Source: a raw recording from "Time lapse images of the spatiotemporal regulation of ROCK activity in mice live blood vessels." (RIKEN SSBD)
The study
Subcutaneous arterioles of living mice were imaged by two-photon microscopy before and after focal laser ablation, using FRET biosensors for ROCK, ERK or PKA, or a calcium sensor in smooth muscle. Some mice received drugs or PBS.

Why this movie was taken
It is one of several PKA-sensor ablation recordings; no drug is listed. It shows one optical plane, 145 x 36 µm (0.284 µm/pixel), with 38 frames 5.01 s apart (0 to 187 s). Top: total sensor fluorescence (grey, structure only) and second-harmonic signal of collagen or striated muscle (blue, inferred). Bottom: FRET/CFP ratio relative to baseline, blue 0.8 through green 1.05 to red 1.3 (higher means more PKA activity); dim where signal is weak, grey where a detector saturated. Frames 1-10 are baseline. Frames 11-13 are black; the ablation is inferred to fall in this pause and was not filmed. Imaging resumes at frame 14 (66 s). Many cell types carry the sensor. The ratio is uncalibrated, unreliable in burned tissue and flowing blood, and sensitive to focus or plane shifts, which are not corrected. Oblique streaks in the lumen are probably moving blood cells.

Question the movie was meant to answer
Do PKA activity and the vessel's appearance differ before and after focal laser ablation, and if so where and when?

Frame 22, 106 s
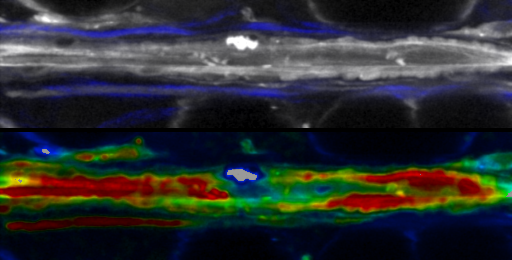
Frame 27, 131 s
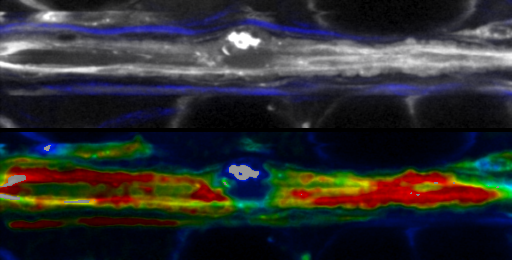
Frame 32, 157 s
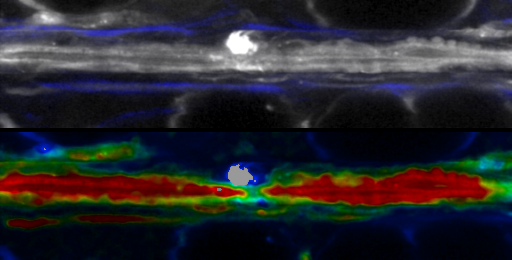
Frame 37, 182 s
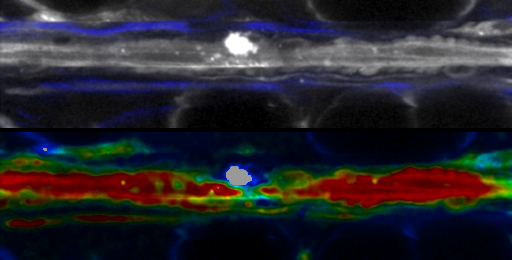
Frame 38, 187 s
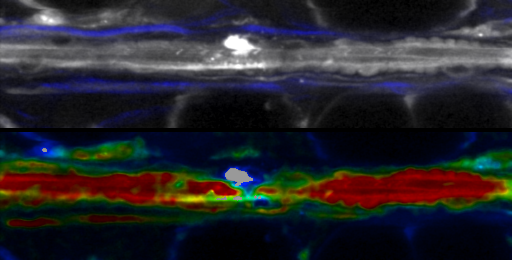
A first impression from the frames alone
An apparently sealed pocket empties within one frame. Seen: at 136 s the pocket is still open while the far side and the near stretch beside the wound look closed. By 142 s it has collapsed, and the outer near channel narrows rather than swelling. Established: blood is nearly incompressible, so its volume must leave. Inference: the contents may have leaked through the damaged wall or plug, escaped along an unseen seam or branch, or lain outside this plane. The clump enlarges over the same period and no obvious cloud of blood cells appears outside the vessel. If this is leakage, it would mark a haemostatic failure followed by sealing.

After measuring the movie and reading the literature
Last blood pocket beside laser wound closes
In one mouse arteriole, a small pocket of open vessel beside a laser wound disappeared between two frames 5 s apart while the vessel was closing down; where its contents went was not seen, and an estimated volume of about four red cells is so small that no leak is needed to explain it.

First, what could not be tested: a z-stack and a plasma label are needed to say where the pocket's contents went, and this file has neither. Cause and route are therefore untested, and this is one event in one movie (0 of 3 other movies show the same event; 2 of 3 show a related one). 

Seen: after the laser shot this arteriole is constricted, with a small dark lumen under the bright clump that marks the wound. Between 136 and 142 s it vanishes. In a fixed box the share of dark pixels falls from 0.62 to 0.01 and stays at or below 0.06. A threshold scaled to local brightness gives a smaller loss, 48.7 to 16.8 um2. The tissue below the vessel does not shift, but a single optical plane could still produce the effect if the vessel itself moved or rolled; scan tears are present. 

The surroundings suggest ordinary closure. The right lumen closed mainly at frame 26, the neck to the left at 28, the pocket at 29, while the left lumen shrank over frames 28-30. At 28-29 the vessel profile narrowed in 7 of 7 segments and the clump grew by about 8 um2. That muscle contraction drives this is inferred. 

The first reader's puzzle was incompressibility. If as deep as it was tall, the pocket held about 200 um3, some four mouse red cells. A seam of 4 um2 over 50 um would hold it, so a leak is not required. In a sister movie, a pocket closed in-plane at both ends was crossed by blood one to three frames later, so an in-plane seal is weak evidence of a real one. In another, a wound pocket filled with bright material within one to two frames. The third shows no equivalent. 

Against my reading: I found no receiver. The left lumen shrank, the neck stayed shut, and the right lumen's gain of 2-6 um2 is within scatter. Two of my supporting details weakened on retest: the pocket's area growth at frame 26 depends on the threshold, and its continuity with the left lumen in frames 26-27 is no clearer than in frames 23-25. 

A leak is neither shown nor excluded. Brightness outside the vessel does not rise at collapse, but that measure cannot see plasma. In ruptured cortical arterioles plasma outlasts red-cell escape (PMC3197572), so the idea is plausible in kind. 

No source paper was found. Verdict: the disappearance is real in this plane; constriction closing a tiny lumen is likeliest (0.60), out-of-plane motion next (0.17), and haemostatic failure remains unproven (0.10).

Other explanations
1. Vessel or pocket moving out of the plane, pocket persisting elsewhere, 0.17. For: one plane, scan tears, vessel midline moves, wall brightness changes over the same frames. Against: nearby tissue stays registered; the pocket does not return in 10 frames. This rival could by itself produce the observation. 
2. Leak through wall or plug, then sealing, 0.10. For: adjacent wound; no in-plane receiver; faint mottled material between clump and collagen in frames 26-31. Against: that signal rises at frame 26, before the collapse, with the bulge; brightness above the clump (42.1 to 40.3) and below the vessel (52.1 to 50.2) does not rise at 28-29. This control has no positive case and cannot see unlabelled plasma. 
3. Filling mainly by platelets or trapped cells, 0.10. For: bright cyan-green fill unlike the red wall nearby; 200522_003. Against: clump area rises by 8 um2 against 32-53 um2 lost, and the wall narrows too. 
4. Display or splice artefact, about 0.01: surrounding tissue is continuous.

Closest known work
Nearest, PMC3197572 (opened): femtosecond rupture of cortical arterioles in mice. Same: laser-wounded arteriole, two-photon imaging; bleeding limited by clotting, red cells stopping (0.66 s) before plasma (17 s). Differs: haematomas of tens of um or more, vessels stayed flowing, no repeat bleeding. Left as new: only one in-plane pocket closing in a constricted vessel, with no demonstrated mechanism. 
PMC8445961 (opened): vein puncture plugs with vaults continuous with the lumen; fixed tissue, no collapse. 
PMC7383902 (opened): review of ERK and PKA sensor mice; repeated thrombus growth and resolution; no wound pocket. 
PMC6736877 (opened): laser-injured cremaster arterioles, platelet kinetics only in the passages read.

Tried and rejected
Field-wide shift and a single scan tear as causes: rejected; local out-of-plane motion is not. Extravascular brightness as a leak signal: no rise, but no positive control. 
My earlier claim that the pocket re-inflated at frame 26 is narrowed: absolute dark area below 80 rose (13.6 to 54.1 um2), but with a relative threshold it was flat (58, 54, 56, 49 um2 in frames 25-28). It darkened and the collagen lifted; growth in area is uncertain. 
My earlier claim that pocket and left lumen were continuous in frames 26-27 is narrowed: the path-darkness test gives 110 and 108, no better than frames 23-25 (98-108), against 134 at frame 28. That test also gives 110 at frame 29, after the pocket has gone, so it does not track closure reliably. 
Fixed-threshold areas in other movies are contaminated, so images and mean grey were used. The local sharp-edge width at the clump is erratic (9.4-13.3 um). PKA ratio in the pocket was not interpreted.

